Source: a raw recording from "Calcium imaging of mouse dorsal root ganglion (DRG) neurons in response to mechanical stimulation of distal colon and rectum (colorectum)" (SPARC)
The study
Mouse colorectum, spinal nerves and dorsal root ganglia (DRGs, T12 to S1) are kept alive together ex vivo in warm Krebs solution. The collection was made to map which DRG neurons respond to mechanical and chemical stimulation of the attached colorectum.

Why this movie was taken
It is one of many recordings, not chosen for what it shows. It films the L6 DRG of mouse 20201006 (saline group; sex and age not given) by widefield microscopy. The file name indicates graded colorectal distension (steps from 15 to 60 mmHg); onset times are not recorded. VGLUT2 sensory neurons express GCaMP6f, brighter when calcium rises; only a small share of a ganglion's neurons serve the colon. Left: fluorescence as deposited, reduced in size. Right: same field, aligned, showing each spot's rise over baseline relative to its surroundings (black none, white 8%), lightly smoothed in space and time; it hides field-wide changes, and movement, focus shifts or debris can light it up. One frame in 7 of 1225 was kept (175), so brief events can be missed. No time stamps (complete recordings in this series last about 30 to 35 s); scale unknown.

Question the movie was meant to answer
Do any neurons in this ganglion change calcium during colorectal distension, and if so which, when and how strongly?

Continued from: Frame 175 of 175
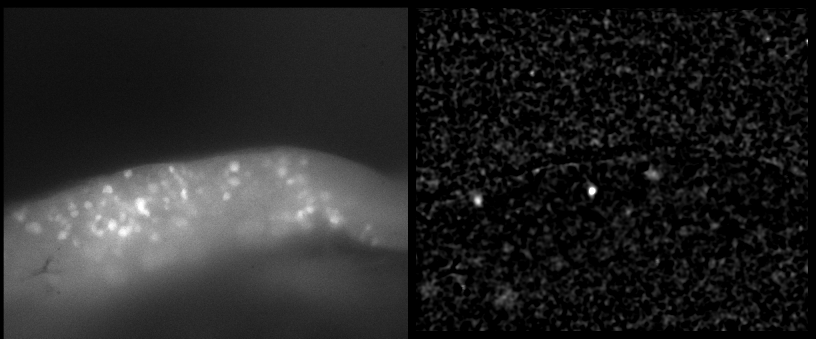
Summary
DRG neurons carry signals from the periphery to the spinal cord. Stretch of the gut wall depolarises sensory endings, and spikes that also invade the soma load it with calcium, which GCaMP6f reports. Times here assume a recording of about 32 s.

The ganglion was displaced four times, at about 4.5–7 s (frames 25–37), 7.5–12 s (42–64), 16.5–18 s (90–97) and 19–24 s (106–129), the last by more than a soma's width. The dense group's deeper neuron rose slowly from the first displacement through the second, when the neuron near the group's end joined weakly; both were back at baseline by 16 s (frame 88). About 0.4 s after the third began, these two and a capsule-side neuron rose together (frame 92) and then decayed. During the fourth all three rose again, more strongly, and a sparse-stretch neuron joined, distinct by 24 s (frame 130). As the tissue moved back, the capsule-side and deeper neurons faded, while the end and sparse-stretch neurons went on. A fifth neuron, at the dense group's edge, rose from 25 s (frame 137), reached the map's ceiling by 27 s (frame 149) and stayed there. A weak sixth spot appeared near 29–30 s and persisted. The end neuron strengthened again at the close, while the sparse-stretch neuron declined. Most somata stayed silent.

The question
The movie answers this partly. Five of dozens of neurons gave reasonably convincing calcium rises: the end, deeper and capsule-side neurons (frames 92–98, again 107–130), the sparse-stretch neuron (130) and the fifth neuron (149). A sixth spot is a weaker candidate. The strongest reached or exceeded 8% over baseline, and clipping hides their true peaks. Frame 130 is strong evidence against displacement, because four somata remained lit as the movement signals vanished.

Pressure was not recorded, but the displacements probably mark the distension steps. Two other recordings of this ganglion show four displacement plateaus of growing size, each about as long as the published 5-second steps (PMC6513768). Their second and fourth plateaus, and the end of their third, fall within a few frames of those here. The first and third begin later here, which is unexplained, so no neuron's threshold pressure can be given. The end, deeper and capsule-side neurons probably responded to distension, though nerve traction is not excluded. The fifth and sixth began after the last displacement eased, so their link to distension is weak.

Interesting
1. Three neurons at matching positions were also active in one of the other recordings. There the deeper neuron rose with the first, third and fourth plateaus, supporting a stretch response (moderate confidence). The end neuron also brightened before the first plateau and long after the last, so some of its firing is probably spontaneous. Recordings with synchronised pressure and steps in shuffled order would separate the two.

2. The end, deeper and capsule-side neurons started together at frame 92, although the third lies far from the others. A shared stimulus explains this better than local coupling through satellite glia. My confidence is moderate. Local probing of the colon would map their receptive fields, and gap-junction block would test coupling.

3. The fifth neuron began more than a second after the largest displacement eased and stayed active for about seven seconds. Afterdischarge, a gut contraction after release, or unrelated spontaneous firing could explain it. My confidence in any one is low. Longer recordings after release, steps of different size, and distension after cutting the colonic nerve supply would separate these.

